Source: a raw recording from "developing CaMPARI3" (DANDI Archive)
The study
CaMPARI is a fluorescent calcium sensor that violet light converts permanently from green to red while calcium is high. It also dims reversibly on binding calcium, the opposite sign to GCaMP. To develop CaMPARI3, the authors expressed CaMPARI1 and candidate variants in mice with viral vectors and compared them by two-photon imaging of living visual cortex.

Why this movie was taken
It is one of many recordings for that comparison. Mouse phpV7-3 (P60) received CaMPARI1 variant 7 by retro-orbital injection of a PHP.N-capsid virus. Visual cortex, 160 µm deep by the recording's name, was imaged at 950 nm during visual stimulation; stimulus type and timing are not stored. Left: fluorescence; active neurons should darken. Right: the same area, with the fall below each pixel's 85th percentile, in noise units, shown as white. The clip runs 0 to 59.6 s in 150 frames, about 0.4 s apart, each averaging 12 raw frames (1-1800 of 9640). It is a 172x172 px crop of a 512x512 field, placed using the clearest local dip in the authors' traces, so not a random sample. Both panels are smoothed; motion and bleaching are uncorrected. Faint mottle is noise; movement, bleaching, stray light or vessel shadows can also show on the right. Scale not recorded.

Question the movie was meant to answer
Does this variant's fluorescence report calcium changes in cortical cells during visual stimulation, and if so where and when?

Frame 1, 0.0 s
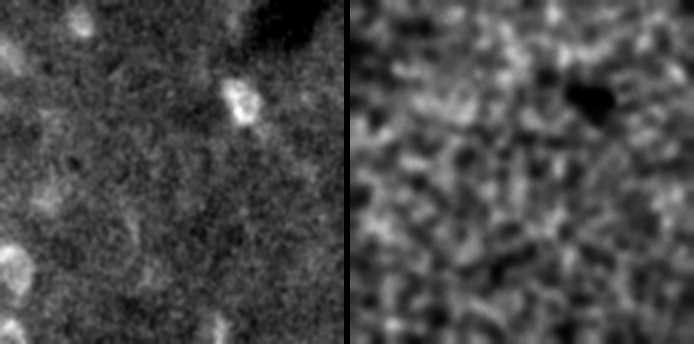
This is living mouse visual cortex, probably layer 2/3 at this depth, where a scattered minority of cells carries enough CaMPARI1 variant 7 to stand out. Most of these are probably neurons, though no cell-type marker confirms it. When visual input drives a neuron to spike, voltage-gated channels admit calcium. In CaMPARI, calcium binds a calmodulin–peptide switch fused to a circularly permuted fluorescent protein, and the unconverted form dims; it recovers as pumps and exchangers clear the calcium. The recording tests whether that reversible dimming follows activity in single cells.

The brightest soma has a luminous rim around a dimmer centre, as expected if the sensor is largely kept out of the nucleus, and a faint process may leave its lower end. Larger labelled cells lie at the edge of the field, and the weak haze between somata is probably neuropil, the mesh of dendrites and axons. The unlabelled gap near the bright soma is probably a blood vessel.

That soma forms the clearest low patch in the dimming map, so it is now close to its own brightest level, consistent with low resting calcium. Elsewhere the map is pale as well as mottled: the neuropil and most other cells start about 5% below their usual brightness. A shortfall shared by the whole field is more likely to come from the recording than from calcium, and it follows no cell outline. One frame cannot show whether any cell responds to the stimulus.

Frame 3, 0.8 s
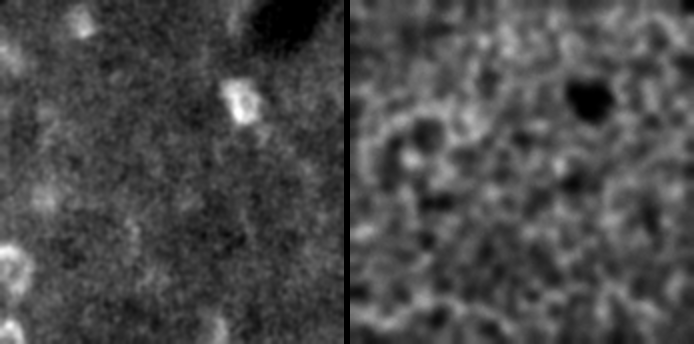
The bright soma shows no calcium response over this interval. It keeps its fluorescence and remains the clearest low patch in the dimming map, so most of its sensor is probably still calcium-free. Action potentials usually raise somatic calcium within tens of milliseconds, and clearance takes longer, so a strong burst might have left a visible dip here. One or two spikes could still be lost in the noise.

The large labelled cell at the edge now shows a clearer rim around its dim centre, probably its nucleus. With no matching cell-shaped dimming, a slight focus shift or noise explains this better than calcium entry.

A small spot in the map has persisted since the start among weakly labelled neuropil, but it matches no visible soma, so I would not call it activity.

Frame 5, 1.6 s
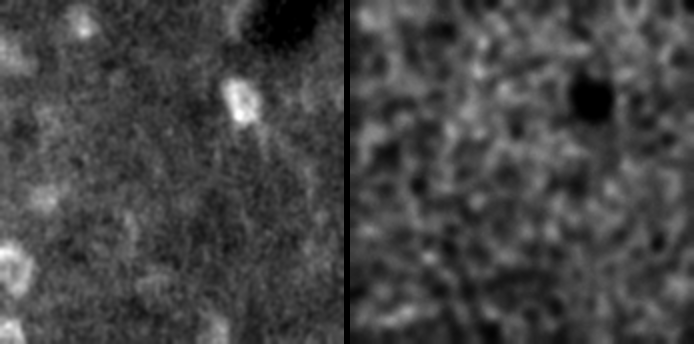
The bright soma still shows no sign of calcium entry. It holds its fluorescence through 1.6 s and stays the clearest low patch in the dimming map, so it has now gone more than a second without a detectable drop. That fits a cell that is silent or firing only sparsely, as many layer 2/3 neurons do in other recordings, but without the stimulus timing this cannot be called a failure to respond.

The process at its lower end is easier to follow, running a short way into the neuropil, and is probably a dendrite. A small focus shift or less noise would reveal it without any change in calcium.

The small spot in the weakly labelled neuropil weakened by 1.2 s and no longer stands out. No labelled cell changed with it, so noise or slight tissue movement remains likelier than local activity.

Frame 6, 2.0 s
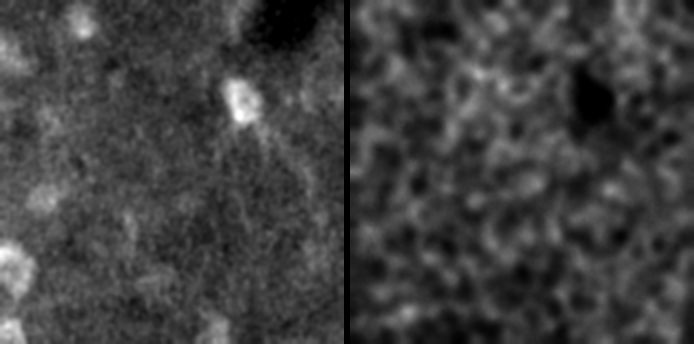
The bright soma stays in its low-calcium state through 2.0 s, with no loss of fluorescence and still the deepest low patch in the dimming map. That patch is slightly reshaped along one upper edge, but the soma itself is unchanged. Calcium entering through somatic channels and diffusing through the cytoplasm should dim most of the cell body together, so a change confined to the margin is better explained by noise.

The process at its lower end can now be followed further, curving away through the neuropil, which strengthens the reading that this is a neuron with a dendrite near the focal plane. The process shows no matching streak of dimming, so there is no sign of dendritic calcium entry either, although so thin and faint a structure could hide a small signal.

The small labelled cell near the upper edge begins to brighten, by nearly 2% against about 0.5% for the neuropil. That direction would fit calcium being cleared, but a rise this small and brief could be noise. The large edge cells gain no more than the field around them.

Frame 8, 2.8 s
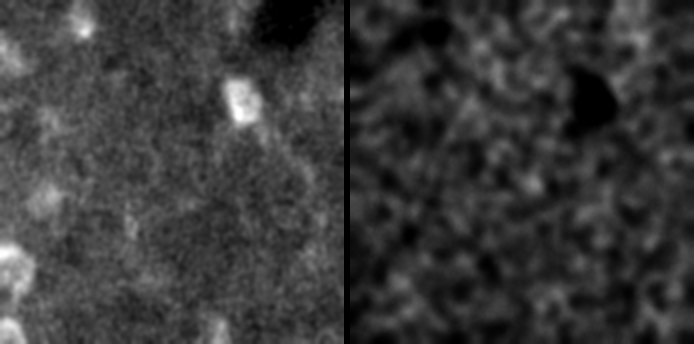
The whole field brightens slightly, and this is probably not calcium leaving the neuropil. The dimming map darkens almost everywhere from 2.0 to 2.8 s while following no cell outline. Another field in this mouse also brightens over its opening seconds, by a similar amount. Light or detector settling, or stray light at the start of a recording, explains that better than a shared fall in synaptic drive, which would not be expected to repeat so closely.

Against this background, the small labelled cell near the upper edge brightens ahead of the neuropil: it gains about 2% while the neuropil gains less than 1%, and it now forms a distinct low patch. It may be clearing calcium left from earlier activity, though one small rise is weak evidence.

The bright soma keeps its fluorescence, and its low patch is slightly broader, giving no sign of calcium entry. One faint spot of dimming persists in neuropil away from any visible soma. It could be a local process, but noise is as likely.

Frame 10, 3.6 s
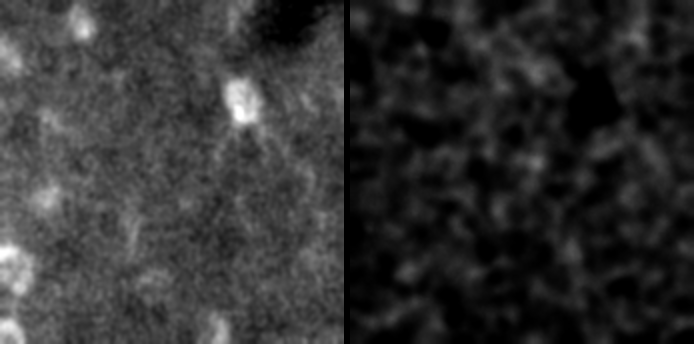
The field-wide brightening continues through 3.2 and 3.6 s, in the neuropil and nearly every labelled cell together, so it still reads better as a change in recorded light than as falling calcium. A shared fall in synaptic drive would have to act on cell bodies and neuropil alike.

Fine structure becomes easier to see as the field brightens. A second thin process is visible at the base of the bright soma, diverging from the first, and a faint rounded profile, probably a weakly labelled cell, is clearer in the lower neuropil. The tissue does not slide sideways and its overall fine pattern stays the same, so stronger signal above the noise may be enough to reveal them. A small change of focus could add to it.

The two processes are probably basal dendrites, strengthening the case for a neuron, perhaps pyramidal. Its soma holds its fluorescence, with no sign of calcium entry. Faint pale streaks in the map near the first process are no stronger than the surrounding mottle, so they are not evidence of dendritic calcium.

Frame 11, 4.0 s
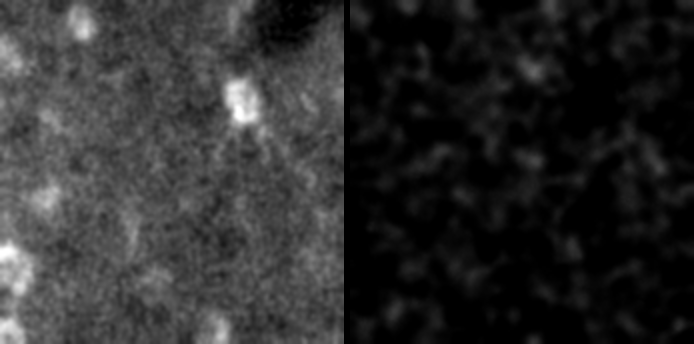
The bright soma remains in its low-calcium state while the field around it completes most of its early brightening. The dimming map darkens over almost the whole field, and the shadow of the probable vessel brightens too, where there is hardly any sensor to report calcium. From the start, dim and moderately bright neuropil have gained about the same amount of light rather than the same fraction, as an added background would produce. Extra stray light or a detector baseline change is therefore likelier than a shared fall in neuropil calcium, although some cells have gained more and a change in excitation may contribute.

The low patch over the bright soma has merged into its surroundings because the neighbouring tissue has caught up, not because the cell lost fluorescence. The processes at its base are no clearer than before, and the one diverging to the side is slightly fainter, so nothing here points to a marked change of focus.

Two small spots of dimming persist in neuropil beside this cell, but neither matches a visible soma or has grown. They could be small processes with raised calcium, though noise is as likely.

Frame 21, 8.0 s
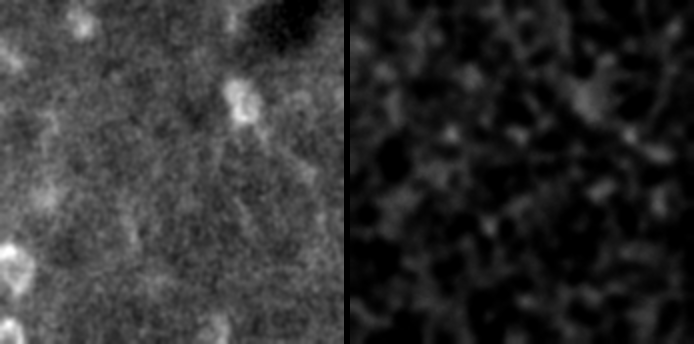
The bright soma gives its first candidate calcium response. It is brightest at 6.0 s, slips through 6.8 and 7.2 s, and by 8.0 s has lost about 8% of its recorded brightness, with a pale patch in the dimming map now lying over the cell body. A fall across the soma over roughly 2 s is what spiking would produce as voltage-gated channels admit calcium faster than it is cleared. The gradual slope suits several spikes better than one brief burst, though smoothing and sensor kinetics may slow it. Recovery toward the bright level would strengthen this reading.

The neuropil also reverses: it reaches its brightest level near 6.0 s, then dims by about 2%, with mottle spreading widely by 8.0 s. Rising synaptic activity could contribute, but excitation or background light could too. The large labelled cells at the edge lose no more than the neuropil, which argues against uniform light loss as the cause of the deeper fall in the soma. However, the soma's centre darkens slightly more than its rim, so a focus shift remains possible.

A weakly labelled cell near those large cells fades slightly ahead of the bright soma, by about 4% between 6.0 and 7.2 s, with a map patch at 7.2 s. It may be a second responder, but its signal is small.

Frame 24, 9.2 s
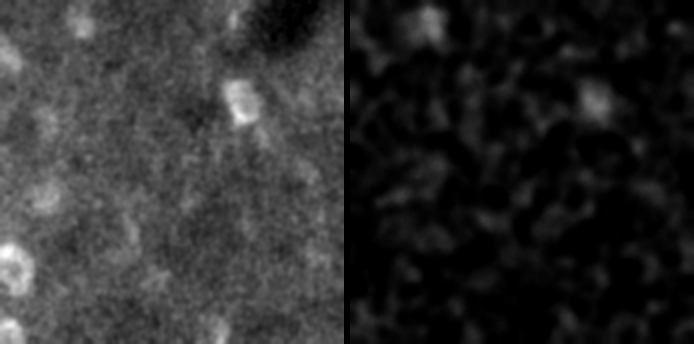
The bright soma's candidate calcium response peaks and begins to fade: its dimming deepens to about 8% at 8.4 s, holds at 8.8 s and then shrinks slightly by 9.2 s without clearing. More than a second of dimming confined to one cell body could mean repeated spiking, but the sensor may stretch it. Purified CaMPARI1 releases calcium at only about 0.3 per second (PMC6202339), and this variant's rate is not stored. The small labelled cell near the upper edge joins it with a delay, fading from about 8.0 s and reaching about 7% by 9.2 s. Nearby neurons can be recruited at different moments, but without stimulus timing the delay cannot be interpreted.

The neuropil brightens back by about 1% while both somata stay dim, so a field-wide light loss cannot explain them. Nor does the tissue slide sideways. A change of focus is harder to exclude: the bright soma dims somewhat more at its probably nuclear centre than at its rim, and several thin processes fade. The large edge cells, however, lose no comparable signal.

The weakly labelled cell near the large cells regains part of its contrast and loses its patch, so any response there was brief.

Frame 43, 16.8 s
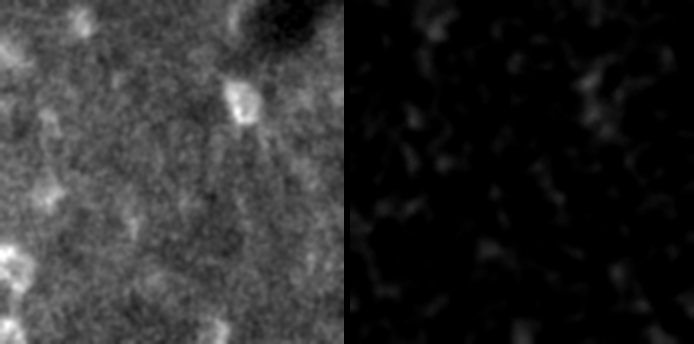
The bright soma completes one probable calcium response and then gives a stronger one. Its first dimming is nearly gone by 10.4 s, as expected when pumps and exchangers clear calcium and the sensor releases it, although the whole field brightens then too and may contribute. The soma dims again from 12.4 s, reaches its deepest level, about 9% down, at 13.6–14.0 s, recovers a little at 15.2 s, dips again near 15.6–16.0 s and is about half recovered by 16.8 s. A second round of spiking before calcium had been cleared probably explains the double dip.

The second response is better evidence than the first: rim and centre dim more evenly, the neuropil loses only about 1%, the nearby process stays traceable and the large edge cells stay bright. That weakens the focus-shift explanation without excluding it. The streaks left at 16.8 s lie partly along the soma's margin, so noise or a small focus change may add to them.

The small upper cell follows the same course at lower amplitude: it recovers by about 10.8 s, dims by nearly 6% at 14.4 s and stays dim through 16.0 s. Shared input could do this. Shared axial motion is the main rival, and without stimulus times neither response can be called visually evoked.

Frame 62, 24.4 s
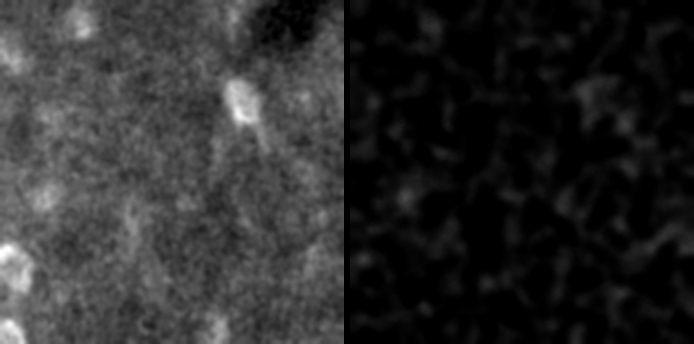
The bright soma returns to a low-calcium state, then probably gives a weaker response. The last streaks over it are gone by 18.0 s, and it stays bright until about 20.4 s with no cell-shaped dimming. That is what pumps and exchangers would produce once spiking slows and the sensor releases its calcium, and it strengthens the case that the dip near 14 s was real.

From 20.8 s the soma fades again, in two steps, to about 5% below its bright level at 23.6 s, roughly half the depth reached near 14 s. The neuropil dims by only about 1%, and neuropil areas of the same size do not usually fluctuate this far, so light loss alone is not enough. The small upper cell and the weakly labelled cell fade too, by about 4% at 24.4 s. Modest spiking in several cells under shared drive would fit.

The evidence is still thinner than near 14 s: the patch over the soma is faint, barely exceeds the mottle and lies partly beyond the cell's edge. The base of its dendrite and a second process stand out while the longer, curving stretch seen at 18.0 s fades, so a focus change may contribute.

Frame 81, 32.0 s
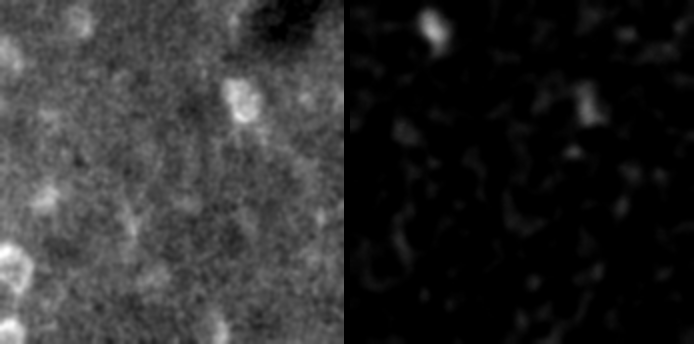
The small upper cell now gives its strongest candidate calcium response so far, and the bright soma gives another clear one. Both are bright at 28.0 s, then lose fluorescence from 28.8–29.2 s, with dimming of 8–9% and distinct patches by 30.8 s. The upper cell's patch persists at 32.0 s, while the soma's has shrunk and weakened. Continued spiking in the upper cell, with calcium clearance gaining in the other, could explain the difference. Their near-coincident onset suggests shared input or a common network state, but without stimulus times it cannot be called visually evoked.

The neuropil brightens through 28.0 s, dims broadly by 29.6 s, then largely recovers by 32.0 s while the two cell patches remain. Field-wide light loss therefore cannot explain them. Movement in depth still might contribute: the bright soma looks rounder with a darker centre, its patch covers only part of the cell, and a faint arc of dimming follows a large edge cell's margin. The field does not slide sideways, however, and that edge cell loses only about 3% and shows no whole-soma patch, which favours cell-specific calcium entry.

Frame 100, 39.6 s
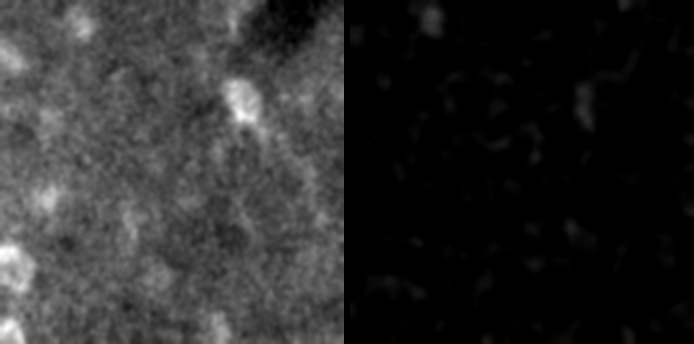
The bright soma and the small upper cell recover from one response and then enter another, probably through a further round of spiking and calcium entry. Recovery is not smooth: both cells fade again briefly near 33.6 s, the upper one to about 8% below its bright level, before calcium clearance wins. The soma is back near its brightest level at 35.6 s; the upper cell still keeps a remnant.

Both dim again from 36.4 s, reaching about 7% by 37.2 s. The soma's patch covers most of the cell body through 38.4 s, then shrinks to a strip along one side by 39.6 s, so this response is weaker than the one near 14 s.

The dendrite stays traceable while the soma dims. The large edge cells lose at most about 3%, briefly, near 36.8 s and recover while the two somata stay dim, which argues against focus or light loss as the whole cause.

Three near-coincident dips in these cells since 29 s strengthen the case for shared input or network state, though shared motion in depth remains possible. Dips several seconds apart could follow a repeated stimulus, but without its timing that is a guess.

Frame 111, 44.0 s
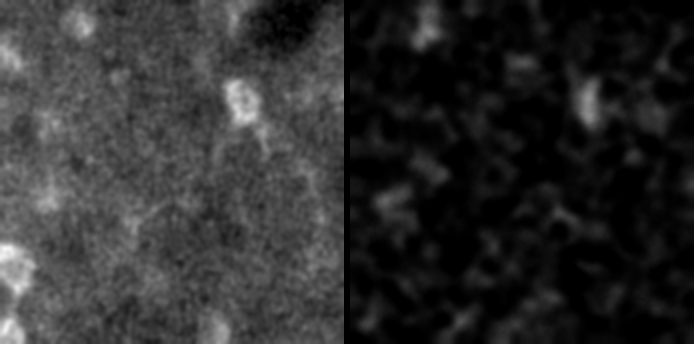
The bright soma and the small upper cell finish clearing calcium, then both begin another candidate response. Their patches are gone by 40.4–40.8 s and the soma stays bright through 42.0 s, so the strip left at 39.6 s was probably the tail of recovery. The upper cell fades first, by about 3–4% at 42.0 s. By 43.2 s a partial patch returns to the soma, and by 44.0 s both cells have distinct patches, as renewed spiking and calcium entry would produce. The weakly labelled cell near the large edge cells fades too, by about 6%.

The neuropil dims with them from 42.4 s, though by less than 2%, and fine structure changes: an arched process emerges in the lower neuropil, a link is visible between the two large edge cells, and the soma turns into a rim around a dark, probably nuclear, centre where its dimming is strongest. A focus shift therefore may contribute, which makes this onset less certain than the dip near 14 s. Repeated dips could follow a stimulus or recurring movement in depth; without stimulus or axial motion records, neither is settled.

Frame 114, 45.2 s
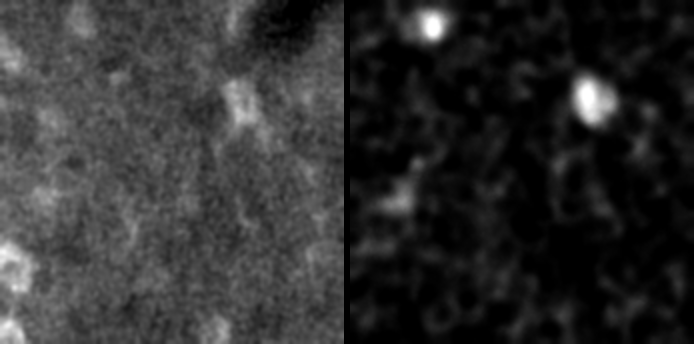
The bright soma and the small upper cell both go deep into the strongest candidate calcium response so far, probably because spiking brings calcium in faster than it is cleared. The bright soma's dimming builds at each step from 44.0 s and spreads from one side to nearly the whole cell body by 45.2 s, as its rim fades too. Both cells reach about 12% below their bright level, and the upper one almost sinks into the neuropil under a compact patch. The build-up over more than a second suits calcium accumulating over many spikes, though a slow sensor would also round it.

A third cell joins them: the weakly labelled cell near the large edge cells falls by about 8% at 44.8 s, with its own pale patch, and is already recovering at 45.2 s. The neuropil is at a low point too, but only by just under 2%, and the large edge cells keep bright rims, so light loss cannot explain falls several times deeper. Focus may still shift somewhat: the arched process fades while a short one appears below the soma.

A faint loop of dimming lies near the soma's basal processes. Dendritic calcium is possible, but noise or changing focus is as likely. The joint response suggests shared drive, not proven to be visual.

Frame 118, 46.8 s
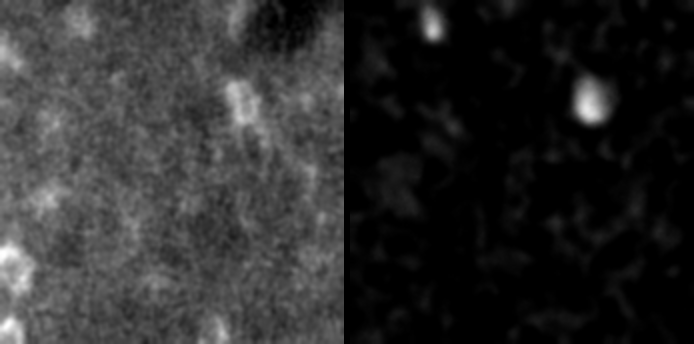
Calcium clearance begins to overtake entry in both responding cells, probably because their firing has slowed. The bright soma's dimming holds near its peak through 46.0 s, then weakens by 46.8 s as its rim brightens again. The small upper cell begins earlier: its patch narrows from 46.0 s, and its body stands out from the neuropil again by 46.8 s. A plateau followed by gradual recovery suits pumps and exchangers lowering calcium while the sensor releases it, though slow unbinding could lengthen the tail.

The neuropil brightens across the field too, so part of the apparent recovery may be a shared rise in light. Both patches nevertheless persist against this brighter background, which supports cell-specific calcium.

The soma's deepest dimming moves from its upper side to its lower end, perhaps through uneven clearance, but slight movement is as likely. The faint loop I noted near the basal processes breaks up rather than following a dendrite, so it was probably noise.

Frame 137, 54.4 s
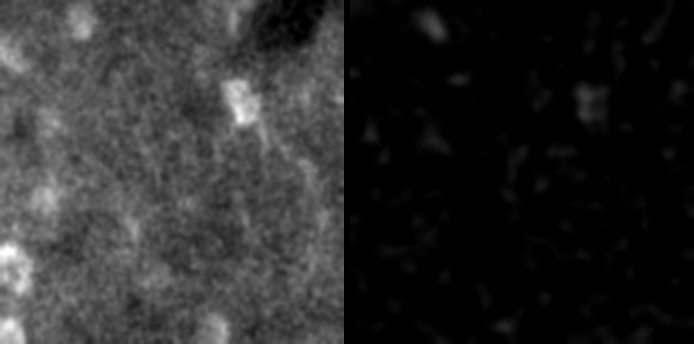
Both responding cells clear most of their calcium, then respond again about as strongly as near 31 s. The bright soma loses half of its extra dimming by about 47.6 s, some 1.6 s after its deepest point, and is almost clear at 49.2 s; the upper cell recovers more slowly and keeps a small remnant. Recovery this quick suggests that firing had slowed and that this variant releases calcium faster than purified CaMPARI1, whose unbinding half-time is about 2.4 s (from the rate in PMC6202339). The whole field brightens at the same time and contributes a little.

Both cells dim again from 50.0 s and are about 9% down by 51.2–51.6 s, with distinct patches over both somata by 50.8 s. The neuropil dims by about 1.5% with them, far too little to account for it, and the large edge cells lose 2% or less. The soma then partly recovers, dips again near 53.2 s and is fading back by 54.4 s, after the neuropil has recovered. Two rounds of spiking would do this. The dendrite fades and then reappears, so focus may contribute.

The soma's main dips now lie roughly 5–10 s apart, too uneven to establish a rhythm. In related work, gratings came every 8 or 12 s (PMC9871923), but this recording's stimulus times are not stored, so neither a repeated stimulus nor a network rhythm can be claimed.

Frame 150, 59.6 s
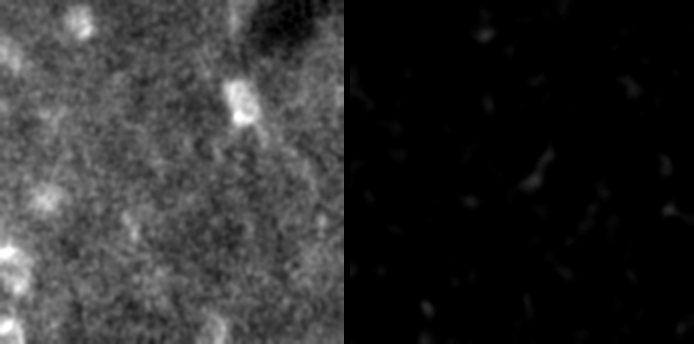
Both responding cells return to a low-calcium state, closing the response that began at about 50 s. The small upper cell's patch is already breaking up at 55.2 s and is gone by about 57.2 s. The bright soma recovers more slowly: it fades slightly again near 56.0 s, when the neuropil also dims by less than 1%, leaves only an irregular remnant along its margin at 58.0 s and is clear by 58.8 s. Calcium clearance after spiking would do this, perhaps interrupted by a little renewed firing in the soma, though the field brightens too and noise may shape the remnant.

The streak in the neuropil at 59.6 s follows no labelled process, so it is probably noise. No new dip has started.

Over the minute, the sensor probably reported repeated, reversible calcium rises in two cells, most clearly near 14, 31, 37, 45 and 51 s, with a third, weakly labelled cell joining at about 45 s, while the large edge cells showed no convincing whole-soma response. Without stimulus times, I cannot call these visually evoked, and movement in depth is not excluded.

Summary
Spiking lets calcium into cortical neurons through voltage-gated channels. CaMPARI binds it and dims, then recovers as pumps and exchangers clear the calcium. The brightest soma, probably a neuron with basal dendrites, showed no calcium entry until about 6 s. It then faded by some 8% to 8.4 s and recovered by about 10.8 s. A stronger dip reached 9% at 14.0 s and cleared by about 18.8 s. A weaker one, about 5%, came near 23.6 s. Clear dips followed near 31, 37, 45 and 51 s, the one at 45 s deepest at about 12%, and the last cleared by 58.8 s. The small upper cell dimmed with it nearly every time, most deeply near 31, 45 and 51 s. A weakly labelled cell probably joined near 45 s, by about 8%. The neuropil brightened by 5% over the first 4–6 s, probably a recording effect, and later dimmed by only 1–2% with most dips. The large edge cells showed no convincing whole-soma response.

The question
The movie answers this partly. The variant probably reports reversible calcium rises in two cells, the bright soma and the small upper cell, most clearly near 14, 31, 37, 45 and 51 s. The frame at 45.2 s shows both at their dimmest; at 59.6 s both are bright again. The neuropil and the large edge cells dimmed far less, so light loss alone cannot explain the dips, and the tissue did not slide sideways. Movement in depth is not excluded. Without stimulus times, no response can be tied to vision, and without spike recordings calcium is inferred. This crop was chosen for a clear dip, so it cannot show how commonly cells respond.

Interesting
1. The two responding cells dimmed nearly together throughout, with a correlation of about 0.85 after the neuropil was subtracted. This could mean a repeated stimulus, shared input or a common brain state; shared motion in depth is the main rival. I am fairly sure of the pairing. The soma's main dips were 5–10 s apart, too uneven for a minute of recording to establish a rhythm. Align traces to stimulus times, and compare with recordings without stimulation.

2. The large edge cells kept bright rims through every dip, losing no more than about 3–5%. They could be untuned or silent neurons, another cell type, or cells whose high sensor level buffers calcium. I am fairly sure they lacked large responses, unsure why. Test with cell-type markers, varied stimuli and simultaneous electrophysiology.

3. The neuropil's early brightening probably does not report calcium: it was similar in dim and brighter neuropil, reached the vessel shadow and recurred at the start of another recording from this mouse. The later 1–2% dips that accompany the cell responses are more interesting. Shared synaptic activity, arousal, out-of-focus light from active cells, excitation or focus could cause them, so confidence is low. Record a calcium-insensitive red reference, pupil size and running together.

